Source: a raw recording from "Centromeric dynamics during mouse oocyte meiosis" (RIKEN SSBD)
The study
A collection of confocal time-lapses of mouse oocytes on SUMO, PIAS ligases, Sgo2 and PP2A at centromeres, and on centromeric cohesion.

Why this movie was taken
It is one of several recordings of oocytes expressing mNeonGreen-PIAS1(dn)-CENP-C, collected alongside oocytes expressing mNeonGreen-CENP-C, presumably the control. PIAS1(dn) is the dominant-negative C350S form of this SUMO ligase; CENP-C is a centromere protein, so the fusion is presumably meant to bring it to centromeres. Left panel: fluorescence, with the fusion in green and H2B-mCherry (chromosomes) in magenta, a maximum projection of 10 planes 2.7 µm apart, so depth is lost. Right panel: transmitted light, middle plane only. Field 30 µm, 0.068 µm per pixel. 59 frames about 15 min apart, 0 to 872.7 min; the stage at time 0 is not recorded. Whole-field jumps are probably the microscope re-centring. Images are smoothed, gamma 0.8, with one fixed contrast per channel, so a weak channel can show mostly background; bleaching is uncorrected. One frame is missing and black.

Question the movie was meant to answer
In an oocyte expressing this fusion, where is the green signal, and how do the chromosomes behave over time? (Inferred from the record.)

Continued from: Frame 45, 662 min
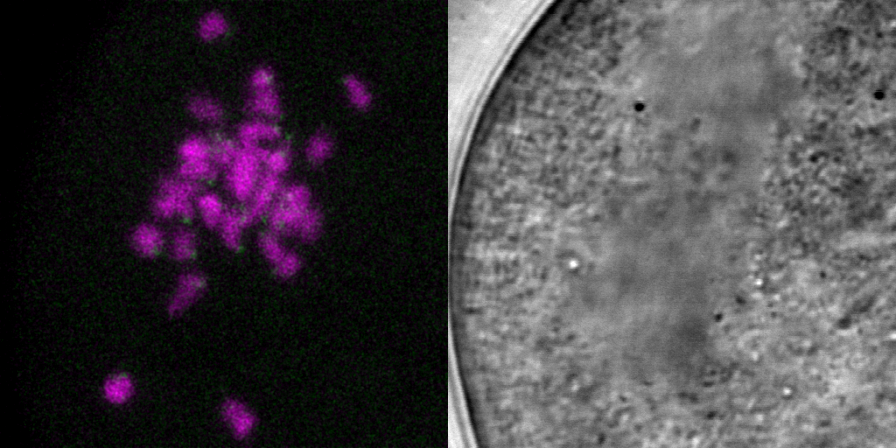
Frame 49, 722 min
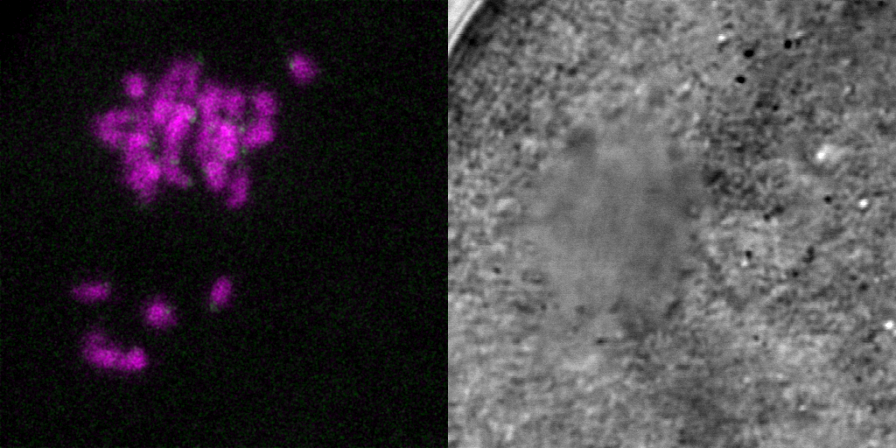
The oocyte remains in meiosis II, with its chromosomes splitting unequally along the spindle instead of aligning. Small bodies move between the main group and the ends. By 722 min most chromosomes form a crowd roughly 12 by 10 µm, while about five bodies sit together beyond a gap of around 5 µm, and one lies off the opposite side. The gap does not mark a clean anaphase II: the sets are very unequal and formed by gradual drift, without a synchronous split.

The granule-free zone is now rounder, about 12 µm across, against a much longer zone at 662 min. The crowd overlies one end of it and the small cluster lies at or just past the other. The spindle has probably shortened or tilted out of the middle plane, and no clear striations help decide. Free chromatids captured by one pole would drift this way, although mono-oriented dyads would too. mNeonGreen foci are faint and mostly single, so sister pairing remains unresolved.

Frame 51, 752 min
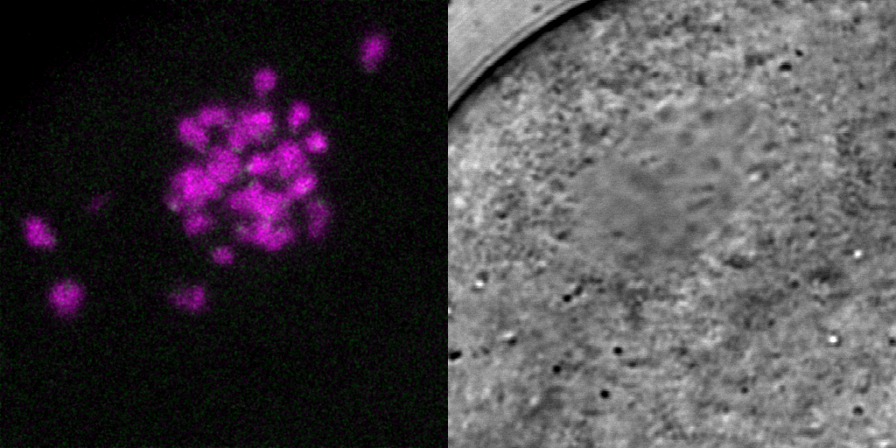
The oocyte stays in meiosis II, and its chromosomes still neither form a plate nor separate as in anaphase. The crowd, about 10 µm across, has loosened into more distinct bodies and now overlies much of the granule-free zone. Rod-like bodies in transmitted light show that several chromosomes lie in the spindle region near the middle plane, some sharing a direction. Tilting of the spindle probably contributed to this change. I would therefore correct the 722-min reading: the crowd and cluster need not occupy opposite spindle ends.

The outlying group has spread out, and several bodies now lie beyond the visible zone. Weak spindle attachment could leave them stranded, although microtubules above or below this plane may still hold them. The lone body on the opposite side fades at 737 min and is clear again by 752 min, probably through movement in depth.

At 737 min two small outliers each carry one mNeonGreen focus facing the crowd; by 752 min few foci remain visible. Roughly 23–25 bodies again suggest some free chromatids, but overlap and possible unequal meiosis I segregation leave this unproven.

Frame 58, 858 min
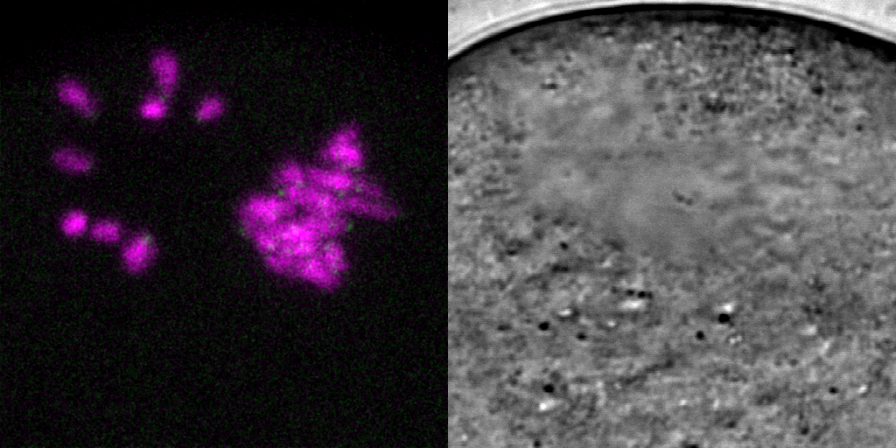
The oocyte is still in meiosis II. Its spindle briefly gathers most chromosomes, but cannot hold them all at the equator. Between 813 and 843 min the crowd tightens into a band across a long, faintly striated granule-free zone, with many rods parallel to the zone. The spindle is therefore elongated and bipolar again, probably seen from the side, so the rounder zone at 722 min was more likely tilt than lasting shortening. Weak mNeonGreen foci lie on both poleward edges of the band, suggesting kinetochores pulled either way, whether on dyads or single chromatids.

By 858 min the band has loosened to about 11 µm across. Eight bodies form an arc round one spindle end, about 5–12 µm from the crowd; the few outliers seen close to its other side at 843 min are no longer distinct. Two or three arc bodies carry faint foci facing inward, plausibly towards microtubules there. Some outliers sat at the field edge in the earlier frames, so part of their apparent accumulation is bodies coming into view. Their scatter without two matching sets argues against anaphase II and fits wandering chromatids, but mono-oriented dyads remain possible.

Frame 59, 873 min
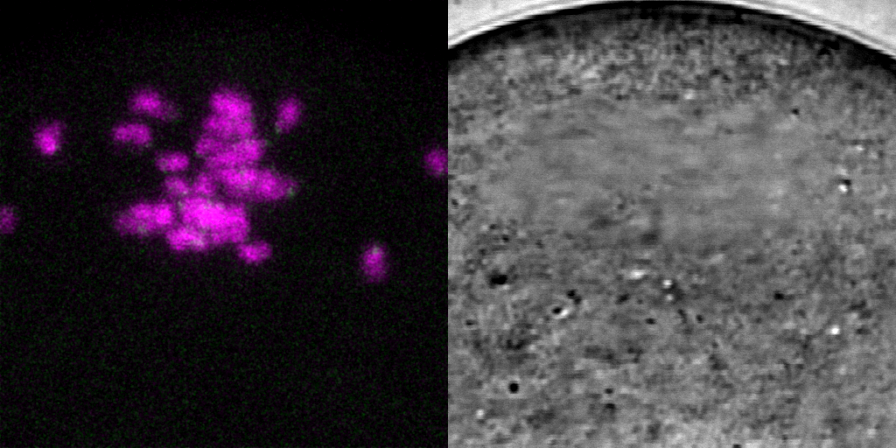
The oocyte ends the recording still in meiosis II, with most chromosomes regathered across a bipolar spindle but several stranded towards both ends. The granule-free zone is now about 22 µm long with faint lengthwise striations parallel to the cortex, so a collapsed spindle is unlikely to explain the scatter. The arc of eight has broken up; some bodies have probably joined the crowd, now a ragged band about 12 µm across with many rods along the spindle axis. Two bodies lie well apart on each side, so this is not anaphase II. Those on the far side may have been outside the field at 858 min, which would correct my impression of one-sided accumulation.

One rod has an mNeonGreen focus at its poleward tip, while a small nearby body's focus faces the crowd. Mixed, unstable attachment of free chromatids fits best overall, but dyads are not excluded. Two control oocytes expressing mNeonGreen-CENP-C keep a compact chromosome plate in meiosis II, whereas two other oocytes with this fusion also scatter. That points to the PIAS1(dn) part, although these controls were recorded on another day and expression levels are not matched.

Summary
Meiosis in oocytes separates homologues first and sisters later. Arm cohesin holds bivalents together until separase cleaves it at anaphase I, while protected centromeric cohesin should pair sisters until anaphase II. This oocyte began with an intact germinal vesicle (0 min) and had condensed chromosomes by 15 min, a pace also seen in a control. Its bivalents dispersed, formed an open ring around the spindle region (about 120–196 min), then moved inward. By 256 min most were stretched along one axis with opposed mNeonGreen foci, implying bi-orientation, but they never formed a tight plate. Homologues had separated by 346 min, with two laggards, and one set moved outward, although a completed polar body was not shown. The retained set was compact from 376 to 406 min without rebuilding a nucleus, then loosened at 421 min and scattered by 451 min. A bipolar meiosis II spindle formed and repeatedly gathered most chromosomes, but some remained off the equator until 873 min, without a recognisable anaphase II.

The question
The movie largely answers where the signal is. The fusion was not concentrated in the germinal vesicle, marked discrete foci at 15 min and coated most chromosomes by 30 min. From 90–150 min it was mainly in compact foci at chromosome tips and edges, probably centromeres: at 150 min a V-shaped bivalent carries one on each tip. It coated the chromosomes again in telophase I (376–406 min) and left the arms as they scattered. Later foci were faint, and no independent centromere marker confirms their identity.

Chromosome behaviour is clear: late, staggered alignment (256 min), homologue separation (346 min) and persistent meiosis II scatter (451–873 min). The dispersed prometaphase and staggered meiosis I alignment also occur in control oocytes expressing mNeonGreen-CENP-C. The scatter stands apart: two controls kept a compact meiosis II plate, while two further fusion oocytes scattered too. Isolated bodies in meiosis II typically held about 3% of the oocyte's H2B signal, against 5% expected for an average dyad, so many are probably single chromatids. Premature loss of centromeric cohesion is therefore likely and associated with the fusion, but few oocytes, different recording days and unmatched expression leave the cause unproven.

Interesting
1. The fusion coats chromosomes after the nuclear envelope breaks and again in telophase I. The first coat fades faster than the foci, so bleaching or depth alone cannot explain it; the second doubles the fusion signal relative to H2B. mNeonGreen-CENP-C also coats chromosomes after envelope breakdown, so PIAS1's DNA-binding domain is not needed for that. Low CDK1 activity might allow the telophase coat. Test CDK1 inhibition and measure fusion exchange by photobleaching, with a kinetochore marker.

2. Anaphase I begins without a tight plate, and two chromosomes lag (346 min). Controls also hold a staggered plate for hours, so this is probably not the fusion's main effect. Faulty attachment is uncertain, since the laggards were not left in the gap. Image Mad2, cold-stable microtubules and cyclin B1 or securin in both groups.

3. Sister chromatids probably part between meiosis I and II. The chromosomes scatter along a bipolar spindle as soon as the telophase mass opens (421–451 min), and two early bodies each hold only about 1% of the H2B signal. Scatter is certain and free chromatids are likely; weakened Sgo2–PP2A protection is a hypothesis. Count chromatids and centromeres in spreads before and after 421 min, stain Rec8 and Sgo2, and attempt rescue by tethering PP2A.

